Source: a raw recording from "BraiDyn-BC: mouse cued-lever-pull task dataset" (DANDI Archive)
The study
Water-restricted, head-fixed mice learned over 15 sessions to pull a lever with the right forelimb within 1 s of a tone and hold it for a water drop, during wide-field cortical imaging and behavioural measurement.

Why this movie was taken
One of many recordings collected to relate cortex-wide activity to movement and learning; not chosen for what it shows, so it may be uneventful. Awake male VG1-GC#51 (VGluT1-Cre::Ai162, 129 days), training day 15. GCaMP6s in excitatory neurons reports population calcium, not single cells, through intact skull. Left panel: blue-excited fluorescence, fixed contrast. Right panel: blue minus violet dF/F against each pixel's 25th percentile in the clip (brighter = more active; -4.3% black to +22.8% white); some blood-flow signal may remain on vessels. Olfactory bulbs top, visual cortex bottom, left hemisphere left. Clip 0-59.4 s, 199 frames, about 0.3 s each (9 raw frames averaged), so faster events blur. Scale not recorded. Tones (0.2 s), each followed by a successful pull: 3.9, 44.9 s; water: 4.5, 45.5 s. Longest lever pulls: 4.2-8.4, 45.1-50.5 s; shorter pulls at about 9, 13.6, 16, 20, 23-25, 30, 35, 39-40, 55 s. Licking accompanies most pulls.

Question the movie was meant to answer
Does activity across dorsal cortex change around tones, lever pulls, licking and water, and where and when?

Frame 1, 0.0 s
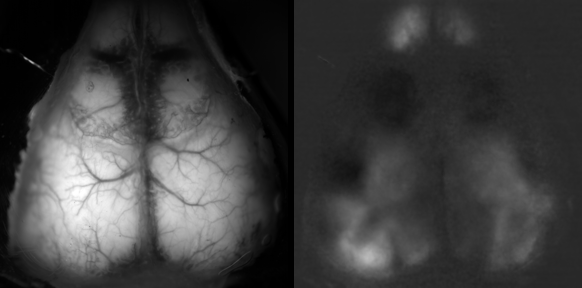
The dorsal cortex of this mouse is a sheet of linked areas: frontal motor areas that plan and drive forelimb and tongue, somatosensory areas that receive touch and limb-position signals, midline retrosplenial cortex, and visual cortex at the back, with the olfactory bulbs in front. Excitatory neurons admit calcium when they fire, and GCaMP6s in them brightens, so each patch reports the summed activity of many cells and their processes, smoothed by the sensor's slow decay. In a trained animal, a tone must be turned into a right forelimb pull, controlled mainly by the left motor cortex, followed by licking for water. The clip tests which areas join in, and when.

Now, about 4 s before the first tone and with no pull listed, the cortex is not silent. Posterior cortex is active, strongest in left lateral visual areas and weaker on the right, and both olfactory bulbs are raised, probably through sniffing-driven input. Parietal and medial somatosensory cortex is mildly elevated on both sides. Frontal motor cortex sits at or below its baseline, as does a left lateral patch, probably face somatosensory cortex. This resembles quiet waiting with spontaneous or visual activity, though one frame cannot show its cause, and residual blood-flow signal may contribute.

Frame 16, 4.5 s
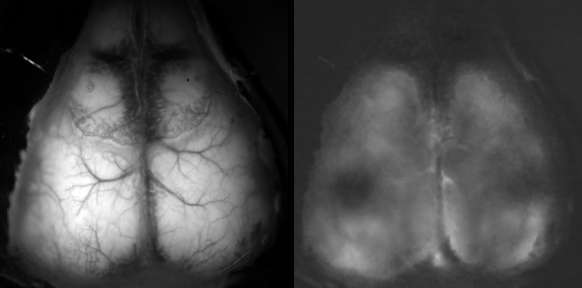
The cortex has gone from alternating regional patterns to broad engagement as the mouse pulls and water arrives. Before the tone, activity switched within about a second: frontal motor cortex and lateral, probably orofacial, somatosensory cortex rose together from 0.3 to 0.9 s, a wider surge at 1.8-2.1 s took in frontal, limb and visual cortex around a single lick contact, and visual areas outlasted it to 2.4 s. Frontal cortex then flared at 3.6 s, while central limb cortex lay below baseline on both sides. Frontal activity therefore preceded the 3.9 s tone and was already falling through it, so the tone did not start it. Body movement on the load sensor was very low from 2 to 4 s, so anticipation, facial movement or a spontaneous fluctuation fits better than whole-body movement.

By 4.5 s, about 0.3 s into the pull and licking, the central somatosensory deficit has filled in, consistent with limb feedback and movement-related arousal. Visual cortex is raised, as is retrosplenial cortex, which began rising at 3.6 s, before the pull; a left lateral patch, perhaps whisker cortex, stays low. Both hemispheres participate despite a right-limb action, suggesting a shared state signal beyond contralateral motor drive. Sharp brightening along the midline vessels probably reflects blood flow or brain motion. Water has only just come, so a reward response cannot be separated yet.

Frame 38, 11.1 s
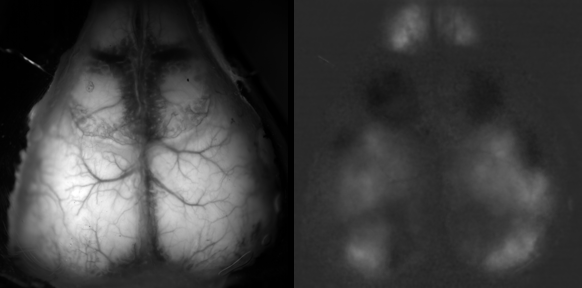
After water, the cortex moves from broad engagement to sustained activity centred on limb and trunk somatosensory cortex, then back to a waiting-like pattern. Limb areas rise on both sides by 4.8 s, stay strong through the held pull, and strengthen again, mainly in forelimb cortex, around the short pull at about 9 s. Lasting over 5 s, until about 10.5 s, this needs continued firing, not just slow sensor decay. Lick contacts run from 4.2 to 9.2 s and body movement is about twice the session average from 6 to 10 s, so limb feedback, posture and licking could all drive it, and its bilaterality argues against right-forelimb input alone. Visual cortex peaks twice, at about 5 s on both sides and again near 7.5 s mainly on the left, and is low by 9.0 s, so areas are not simply scaling together. The olfactory bulbs brighten between 4.8 and 5.7 s, perhaps with sniffing; they were also active before any tone, so this is not reward-specific.

By 11.1 s, with no pull listed, frontal motor cortex has dropped below baseline while the bulbs and lateral visual areas remain raised, much as at the start. That recurrence supports a between-movement state.

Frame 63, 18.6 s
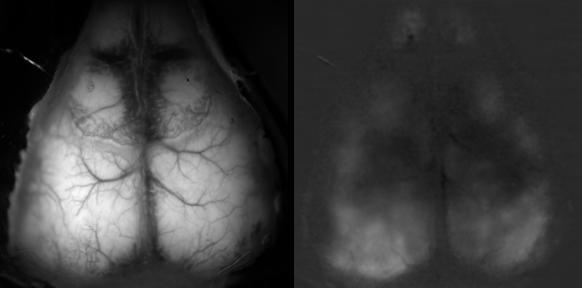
The cortex twice enters a broad, bilateral active state around uncued pulls, so neither tone nor water is needed to produce it. Lateral somatosensory cortex begins rising by about 12 s. By 13.5 s, frontal motor cortex, lateral somatosensory and retrosplenial cortex are active together, near the pull listed at about 13.6 s. Most of this fades by 15.0 s, leaving right lateral cortex and lateral visual areas raised. Frontal and retrosplenial activity then returns from 15.3-15.6 s, before the pull at 16.0 s and around a low central limb area that fills in only as the pull begins, an order consistent with preparation followed by limb feedback. Both surges collapse within about 1.5 s, suggesting brief firing followed by sensor decay, unlike the sustained response after water. The lick sensor records no contact around the first pull, so movement or arousal fits that surge better than licking; a lick accompanies the second.

The olfactory bulbs are quiet as each surge builds and peak about 0.5-1 s after the pulls, at 14.1-14.4 and 17.1 s, perhaps as sniffing changes.

By 18.6 s, visual cortex is broadly active, especially on the left, while central somatosensory cortex is low, a pattern like that before the first tone. Darkened midline vessels mean blood flow may deepen that low.

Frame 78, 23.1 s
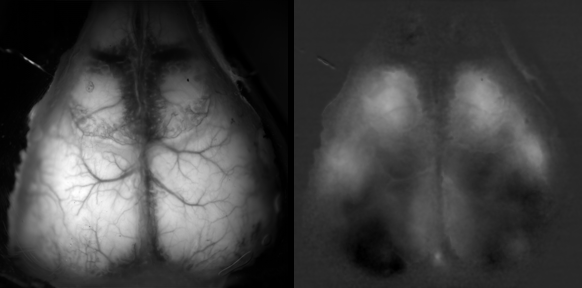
The cortex repeats a sequence before each of two uncued pulls: central somatosensory cortex falls on both sides, then activity spreads as movement begins. The deficit is deep at 19.2 s and, near the pull listed at about 20 s, gives way to moderate, nearly cortex-wide activity with brighter lateral posterior patches. It returns by 21.6-22.2 s while frontal motor cortex is already mildly raised. A similar low preceded the first tone, so it may mark stillness with little limb feedback, although active inhibition or delayed blood flow could contribute.

By 23.1 s, as the 23-25 s pulls begin, frontal motor and lateral, probably orofacial, cortex are strongly active on both sides, retrosplenial cortex is raised, and central somatosensory cortex has only partly recovered. This suggests motor and facial or licking drive over a shared arousal signal; vessel edges hint at blood flow or motion. Left visual cortex stays low, unlike at 20.1 s, so pulls do not recruit one fixed map. Visual cortex and bulbs are also low at 21.6-22.2 s, weakening my idea of one waiting state.

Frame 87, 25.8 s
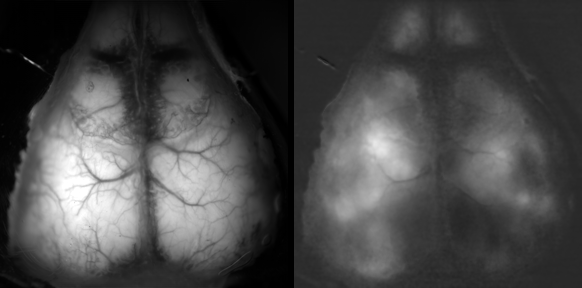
The cortex shifts from frontal motor drive to somatosensory activity as the 23-25 s pulls proceed, consistent with movement commands giving way to feedback from the limbs and body. Frontal motor and lateral, probably orofacial, cortex are strongest at 23.4 s. By 24.0 s activity has filled central somatosensory cortex on both sides, where it holds through 25.2 s while frontal and retrosplenial cortex fade. As after water, somatosensory activity outlasts frontal activity, so reward is not needed for this order. The olfactory bulbs appear by 24.0 s and stay active, perhaps as sniffing resumes.

Between 25.2 and 25.8 s, left somatosensory cortex, probably its forelimb area, flares from about 11% to 19% above baseline while its right counterpart stays near 11%. A very short further pull is recorded at 25.5 s, and this side receives right-forelimb input, so feedback or drive from that pull is the likeliest cause. Left posterior lateral and visual areas rise too, so this is not purely a forelimb response. The abrupt rise points to new firing rather than slow sensor decay.

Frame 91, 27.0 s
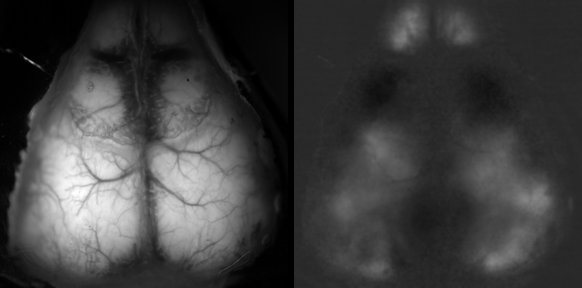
The cortex leaves the movement-related pattern: the left limb flare fades while activity settles into lateral posterior and visual areas, increasingly on the right. With no pull after the brief one at 25.5 s, left somatosensory cortex holds its peak to about 26.1 s, then falls smoothly over the next 0.9 s. That is slow enough for its neurons to have largely stopped firing while GCaMP6s decays, as expected if the 25.5 s movement caused the flare.

The decline is not global. Right lateral posterior cortex strengthens through 26.4-26.7 s, and right visual cortex rises by 26.7 s and holds as the left dims by 27.0 s, so new firing continues there. Frontal motor cortex reaches baseline at 26.7 s and sinks below it on both sides by 27.0 s, and retrosplenial cortex is low, suggesting withdrawn motor drive, though delayed blood flow may deepen the low. The bulbs stay active, perhaps with sniffing.

This resembles 0 and 11.1 s, supporting a recurring between-movement state, although 21.6-22.2 s showed it is not the only one.

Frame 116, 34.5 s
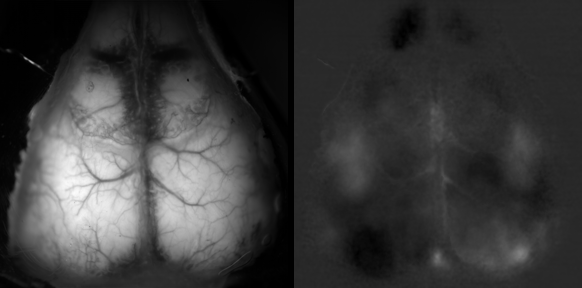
The cortex recruits frontal motor and somatosensory areas around the uncued pull at about 30.4 s while visual cortex drops out, so this pull does not simply raise the whole cortex. Visual areas are still active at 28.2 s but fall by 29.4 s, as left limb and trunk somatosensory cortex begins to rise. That rise leads the listed pull by about 1 s, so it cannot all be feedback from it. At 30.6 s motor and somatosensory cortex are active on both sides, with a left central focus consistent with right-forelimb drive or feedback, while visual cortex lies below baseline. Bright midline vessels suggest blood flow or motion contributes.

By 32.1 s most of this has faded, leaving frontolateral, probably orofacial, strips and renewed bulb activity. The only lick contact near this pull is at 30.7 s, so the late strips would need mouth or whisker movement that does not touch the spout. Right visual cortex then brightens at 33.0-33.3 s. By 34.5 s lateral somatosensory, perhaps whisker, cortex is active on both sides, while left visual cortex and the bulbs are low. The visual asymmetry argues against arousal alone.

The next pull is near 35 s, but the preceding central somatosensory low is shallow and mainly right-sided, weakening the idea of a fixed pre-pull sequence.

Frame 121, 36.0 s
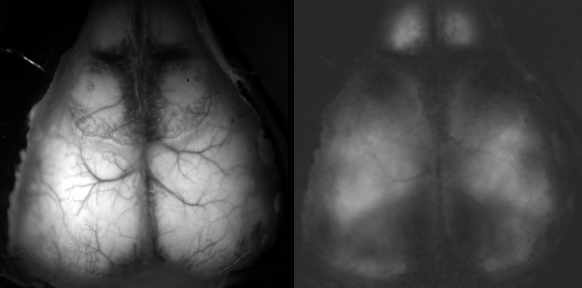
The cortex activates frontal, lateral and limb areas almost together around the uncued pull near 35 s, and somatosensory activity then outlasts frontal activity. At 34.8 s, just after the pull begins, forelimb and lateral, probably orofacial or whisker, somatosensory cortex are already stronger than frontal motor cortex on both sides, so at this time resolution motor drive does not visibly lead feedback. By 35.1 s limb cortex is stronger still and the left visual deficit has filled in. Frontal motor cortex then fades from 35.4 s, whereas somatosensory cortex holds and its strongest activity moves from the lateral focus toward posterior whisker and trunk areas by 36.0 s. Strengthening there requires new firing, probably driven by whisking, posture or limb feedback. Retrosplenial cortex stays weak, and the near-symmetry again argues against right-forelimb input alone.

The olfactory bulbs climb from below baseline to strong activity between 35.1 and 36.0 s, perhaps as sniffing resumes. Similar rises within about a second after earlier pulls suggest that bulb activity follows pulls with a delay, though it also occurs between them.

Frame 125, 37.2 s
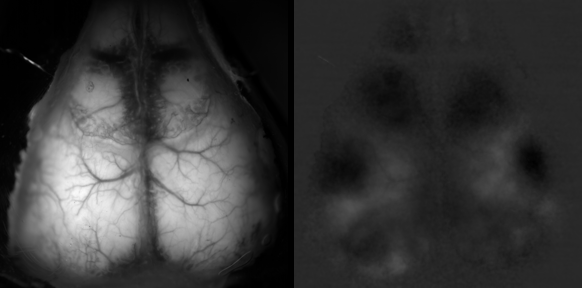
The cortex shuts down region by region after the 35 s pull, with frontal motor and lateral cortex falling lowest. Left posterior lateral cortex, perhaps whisker cortex, and the olfactory bulbs hold their peak to 36.3 s, while frontal motor cortex is already sinking. From 36.6 s both hemispheres dim together, and lateral somatosensory cortex, probably orofacial or whisker, drops below baseline and reaches about 3% under it by 37.2 s. Limb, trunk and posterior strips fade more gradually and stay mildly raised, which fits reduced firing followed by GCaMP6s decay.

The shared frontal and lateral low could reflect withdrawn movement and facial drive or inhibition after activity; delayed blood flow absorbing light could deepen it.

The bulbs fall to baseline, the left slightly below, in about 0.9 s, so their post-pull activity is transient. Unlike at 27.0 s, low frontal cortex now accompanies quiet bulbs, confirming that the two vary independently.

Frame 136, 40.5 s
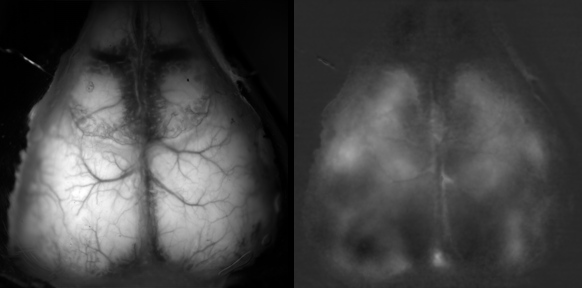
The cortex surges twice around the uncued pulls listed at 39.2 and 40.1 s, with different areas leading each time. At 38.4 s limb somatosensory cortex dips slightly as midline areas rise, and a ring of cortex around central left visual cortex brightens by 38.7 s, before the first pull. By 39.0 s frontal motor, lateral orofacial or whisker, and retrosplenial cortex are active on both sides around central limb cortex, which is left near baseline and only mildly filled by 39.3 s. Limb cortex is therefore spared rather than deeply lowered, so this pull gives only weak support to a pre-movement low. No lick contact is recorded then, so movement or arousal fits better than licking.

Activity falls almost to baseline by 39.9 s. That is fast for GCaMP6s decay alone, so blood flow or brain motion may contribute. By 40.5 s, during the second pull and licking, frontolateral and limb somatosensory cortex rise again, strongest in a left lateral, probably orofacial, focus, while retrosplenial cortex stays weak, suggesting facial, licking or forelimb drive; bright midline vessels show contamination.

Central left visual cortex stays low while its surround is active at 38.7-39.3 s, so visual areas act separately. The bulbs climb only from below baseline to about baseline after the first pull, so any delayed response is small here.

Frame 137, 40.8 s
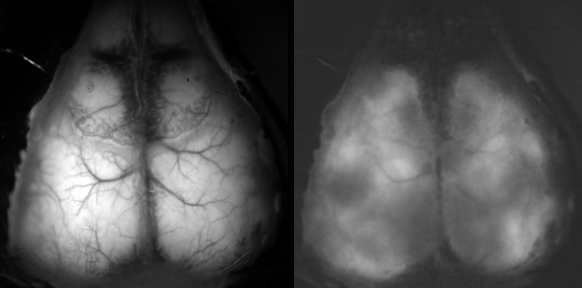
The second surge spreads from frontolateral cortex into most of the dorsal cortex within 0.3 s, just after the pull recorded at 40.1-40.6 s. Frontal motor and orofacial areas stay active on both sides, while left limb somatosensory cortex sharpens into a compact focus stronger than its right counterpart. This fits right-forelimb feedback, perhaps from lever release, though the bilateral rise again suggests posture, the licking recorded at 40.2-40.5 s, or arousal as well.

Posterior cortex joins late: the central left visual low fills in, right lateral visual cortex strengthens, and retrosplenial cortex rises to a mild level. A left lateral patch, probably whisker cortex, stays relatively low, though above baseline, and its right counterpart is less clearly so, which argues against a uniform arousal signal. The midline vessels switch from bright to dark, so brain motion or blood flow probably exaggerates the overall rise, but not its regional pattern.

The bulbs remain near baseline, but so soon after release this does not yet test a delayed post-pull response.

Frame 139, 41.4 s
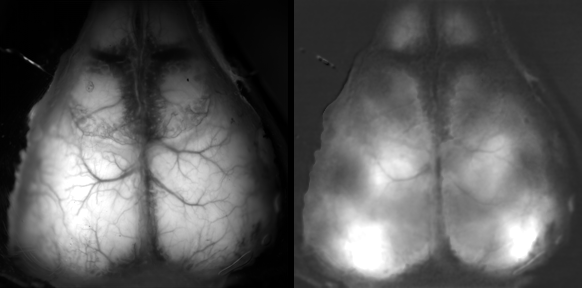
The cortex shifts its activity from front to back: visual areas fire strongly on both sides while frontal motor and lateral, probably orofacial, cortex fade. By 41.1 s visual cortex has brightened sharply, and by 41.4 s its core reaches the display ceiling, over about twice the area on the left, where cortex had been low around the 39-40 s pulls. A rise this fast needs a burst of new firing. An eye movement, a visual change or spontaneous activity could cause it, but a simple global arousal signal would not lower frontal cortex at the same time.

Limb somatosensory cortex also strengthens, still more on the left, so limb feedback or posture probably outlasts motor drive, as after earlier pulls. A left lateral patch, probably whisker or orofacial cortex, is already declining while its surroundings brighten; it and its weaker right counterpart stand out as relative lows but remain about 4-6% above baseline.

The olfactory bulbs rise together from 41.1 s, perhaps with sniffing, within a second of the pull's end, supporting a delayed post-pull response.

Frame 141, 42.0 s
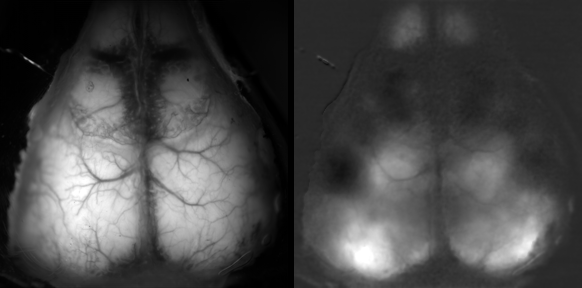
The cortex withdraws from the post-pull burst from front to back and settles into a posterior-dominated state with no pull listed. Frontal motor cortex, already fading at 41.4 s, sinks slightly below baseline in patches on both sides by 42.0 s, consistent with motor drive ending. Left visual cortex holds near its peak to 41.7 s while the right begins to dim; both then shrink but remain the most active areas, which fits less firing plus slow GCaMP6s decay. Limb somatosensory cortex fades too, and its left-right difference narrows, so any right-forelimb feedback is probably ending.

The left lateral patch, orofacial or whisker cortex, drops about 2% below baseline while its right counterpart only reaches baseline. Reduced mouth or whisker input or local inhibition could explain this, though delayed blood flow may deepen it.

The bulbs stay active to 41.7 s, then weaken slightly. Low frontal cortex with active bulbs and visual cortex again resembles 11.1 and 27.0 s, strengthening the case for a recurring, though not exclusive, between-movement state.

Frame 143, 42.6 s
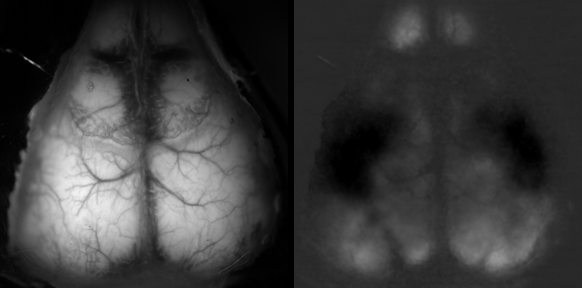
The cortex lets its posterior activity run down while lateral somatosensory cortex, probably orofacial and whisker areas, falls far below baseline on both sides. The low starts in the left lateral patch at 42.0 s and extends forward and toward the midline by 42.3 s; the right side lags, becoming comparably deep only by 42.6 s. A similar lateral low came about 2 s after the 35 s pull, so it may be a recurring aftermath of facial movement. The blue-excited fluorescence itself falls nearly 5% below its own baseline, while the blood-flow reference implied by the two panels shifts only about 1%, so most of the low is probably lost calcium signal, through reduced whisker and mouth input or local inhibition.

Left visual cortex loses much of its peak between 42.0 and 42.3 s, perhaps too fast for GCaMP6s decay alone, so blood flow may contribute. Limb cortex fades toward baseline, with no left-sided excess remaining. The anterior frontal dips recover toward baseline by 42.6 s and the bulbs stay active, so the front-low, back-high state I noted at 42.0 s was brief and is already changing, over 2 s before the tone.

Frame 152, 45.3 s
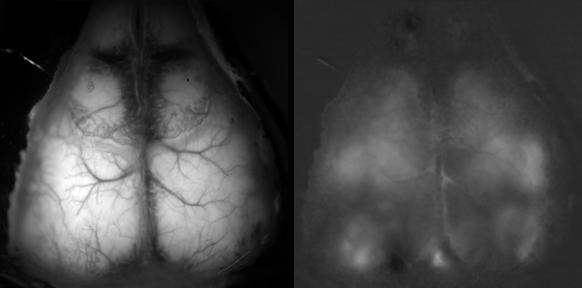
The cortex activates frontal and lateral areas before the second cue, then recruits limb areas as the pull begins. The lateral low lasts to 43.2 s and clears from 43.5 s. By 44.4 s, before the 44.9 s tone, frontal motor cortex and lateral somatosensory foci, probably orofacial or whisker, are active on both sides. As at 3.6 s, the tone did not start this, so anticipation, facial movement or spontaneous activity could.

By 45.0 s, around the tone, these areas show no clear further rise. By 45.3 s, early in the pull and licking, activity fills left limb somatosensory cortex, while its right counterpart is slightly lower near the midline. This side difference fits right-forelimb drive and feedback; the broader bilateral rise suggests posture, licking or arousal. Water comes only at 45.5 s, at the end of this averaged frame or after it, so its delivery can hardly explain the rise, though bright midline vessels suggest blood flow or motion adds to it.

A left visual patch, low since 43.2 s, remains partly low. The bulbs fade from 43.5 s and are quiet at the cue, as around several earlier pulls.

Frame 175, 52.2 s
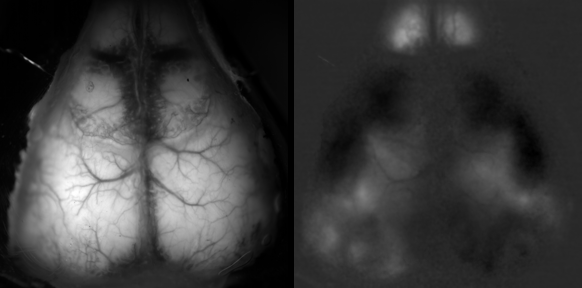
The cortex holds limb and trunk somatosensory areas active through the second long pull, then shuts down from the front and sides after release. Limb areas are strong on both sides by 46.5 s, but the left stays a few percent above the right through most of the hold, as right-forelimb input would predict. They persist after frontal motor and lateral, probably orofacial, areas have faded by 47.7 s, although lick contacts continue to 50.0 s, favouring limb or posture feedback over licking alone; body movement is high, about three times the session average at 48-50 s. Such sustained signal needs continued firing. As in the first rewarded trial, it spans the hold, but water came in both, so reward, licking and holding cannot be separated.

Visual cortex drops by 49.8 s, then rises within a broad surge at 51.0 s, just after the 50.5 s release. By 52.2 s frontal and lateral cortex is well below baseline on both sides, with limb and posterior strips only mildly raised. This repeats the lows after the 35 and 39-40 s pulls; loss of movement drive, inhibition or delayed blood flow could explain it.

The bulbs rise by 46.5 s and stay strong, perhaps through sniffing, so their post-pull activity is not always transient, as I suggested at 37.2 s.

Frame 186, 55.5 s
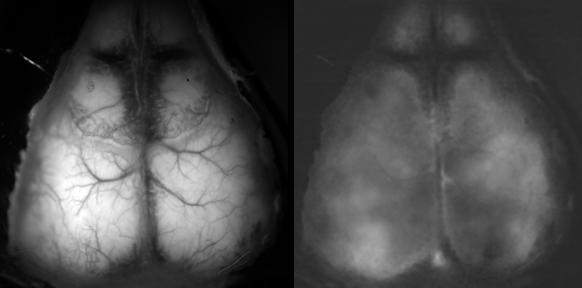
The cortex stays quiet after the second long pull, then surges almost everywhere around the uncued pull near 55 s. The limb and posterior strips run down by 53.4 s, consistent with firing ending and GCaMP6s decaying. The lateral low eases at 53.4 s but deepens again by 54.3 s, mainly in left frontolateral, probably orofacial, cortex. That second dip, with no pull or lick listed and little body movement since 52 s, suggests the low is not simply a fading aftermath of movement. The bulbs weaken gradually to 54.9 s.

Right lateral, probably whisker, cortex fires first: a focus appears at 54.0 s and is clear by 54.9 s, before the rest of the cortex rises, perhaps from left-whisker contact or movement. By 55.5 s frontal, somatosensory and visual areas are active on both sides, strongest in left visual cortex. Arousal and movement could drive this breadth, but bright midline vessels and slight brightening beside the cortex mean blood flow or motion inflates it.

Neither a deep central somatosensory low nor strong frontal activity precedes this pull, so the pre-movement low seen at 19.2 and 21.9 s is not a fixed requirement for a pull.

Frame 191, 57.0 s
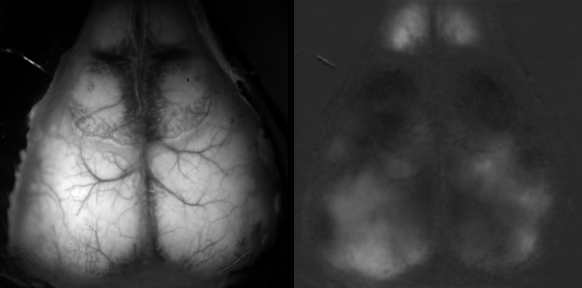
The cortex withdraws from the pull-related surge from front to back, returning to the posterior-dominated state seen at 11.1, 27.0 and 42.0 s. The surge peaks at about 55.8 s. Frontal motor cortex then fades from 56.1 s and sinks below baseline on both sides by 57.0 s, as expected if motor drive ends, though delayed blood flow may deepen the low. The bright midline vessels fade too, so blood flow or motion probably inflated the peak.

Somatosensory cortex outlasts frontal cortex again, but now more strongly on the right. Its activity there contracts over about 0.9 s into a compact focus, probably limb or trunk cortex, consistent with falling input plus GCaMP6s decay. Left-limb movement or posture fits better than right-forelimb feedback. Left visual cortex stays high to 56.4 s, then dims slowly.

The olfactory bulbs strengthen from 56.1 s as cortex fades, so new input, perhaps sniffing, drives them. This supports the delayed post-pull rise again.

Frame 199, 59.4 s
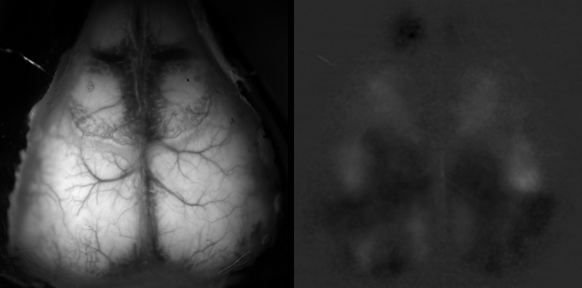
The cortex completes its shutdown after the 55 s pull, then begins a new frontal and lateral activation. The low first deepens at 57.3 s in left forelimb sensorimotor cortex, the area most tied to the pulling limb, and reaches the lateral rims of both hemispheres by 58.2-58.5 s, repeating the lateral lows after the 35, 39-40 and 50.5 s pulls or release. Visual cortex and the right limb focus shrink gradually, as expected from falling firing plus GCaMP6s decay. By 58.5 s visual cortex is below baseline, so inhibition or delayed blood flow may add to the drop.

By 59.1 s frontal motor cortex is mildly active and a right lateral, probably whisker, focus appears; its left counterpart follows at 59.4 s. This rise needs new firing, perhaps with whisking or preparation. Central somatosensory cortex stays low and the bulbs are quiet, the left below baseline, much as before several earlier pulls. No pull is listed and the clip ends here, so whether this predicts movement remains untested.

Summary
Excitatory neurons across the dorsal cortex fire in shifting regional groups, and GCaMP6s reports each area's summed calcium. Activity before the first tone was posterior, with active olfactory bulbs (0.0 s). Frontal motor and lateral, probably orofacial or whisker, cortex often activated around pulls, cued (4.5, 45.3 s) or uncued (13.5, 23.1, 39.0, 40.5 s). Averaged over eleven pull onsets, frontal and lateral cortex begin rising in the last second before the pull, whereas limb cortex rises only as the pull starts and peaks just later, consistent with motor drive giving way to body feedback, although at 34.8 s all rose together. Limb activity lasted longest in the two rewarded, held pulls (4.8-10.5 and 45.6-51.6 s).

Most activity was bilateral, suggesting posture, licking or arousal beyond right-forelimb control, but left limb cortex exceeded the right just after short pulls (25.8, 40.8 s) and through the second hold. Afterwards frontal cortex often faded first, leaving posterior activity (27.0, 42.0, 57.0 s), and lateral cortex sometimes fell far below baseline (42.6 s). The order varied between pulls, and visual cortex and the bulbs often changed independently. Frontal and lateral areas were rising again at 59.4 s.

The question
Partly. Activity clearly changes around pulls: frontal and lateral areas at 23.1, 39.0 and 40.5 s, then limb somatosensory cortex at 24.0-25.8 and 40.8-41.4 s, with broader surges at 40.8 and 55.5 s. Uncued pulls show that neither tone nor water is required, and pulls without lick contacts (13.6, 39.2 s) show that spout licking is not required either. No tone-specific response is resolved: frontal activity preceded both tones (3.6, 44.4 s), and 0.3 s averaging blurs fast responses. In another licking task, widespread pre-response activity largely tracked anticipatory movements [PMC8285666], so unrecorded facial movement is a real alternative here. Sustained activity followed water (4.8-10.5, 45.6-51.6 s), but both rewards came during long pulls with continuous licking and raised body movement, so reward, holding, licking and posture are inseparable. Two rewarded trials, no face or whisker record and residual blood-flow or motion signals prevent firm attribution.

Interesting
1. Lateral somatosensory cortex drops deeply about 2 s after several pulls (37.2, 42.6, 52.2, 58.5 s); in the deepest case the left side led. Frontal and lateral activity also fell about 2 s after pulls ended in two other clips, from another session of this mouse and from another mouse. The uncorrected fluorescence falls as far while the implied blood-flow reference changes only about 1%, so lost facial input or inhibition is likelier than blood flow. I am confident of the drop, not its cause; a second dip came with no pull (54.3 s). Face video and interneuron recordings could distinguish these.

2. The olfactory bulbs are usually quiet at pull onset and brighten one to two seconds later (14.1, 36.0, 41.4, 46.5, 56.4 s), but are also active between pulls. The same delay appears in other clips of this mouse and in other mice, so I am fairly confident of the timing and unsure of the cause. Resumed or altered sniffing is plausible, since bulb output follows sniffing in awake mice [PMC6306510]. Nasal-airflow recording aligned to many pulls, with odour controlled, would test it.

3. Visual cortex changes separately from movement areas and differs between hemispheres: low on the left at 40.2 s, it fires strongly on both sides by 41.4 s as frontal cortex fades. Elsewhere visual cortex is less bilaterally symmetric at rest than in locomotion [PMC10592480], so internal state could contribute, as could eye movement or visual input. I am confident of the dissociation, not the cause. Pupil tracking and recordings in darkness would help.

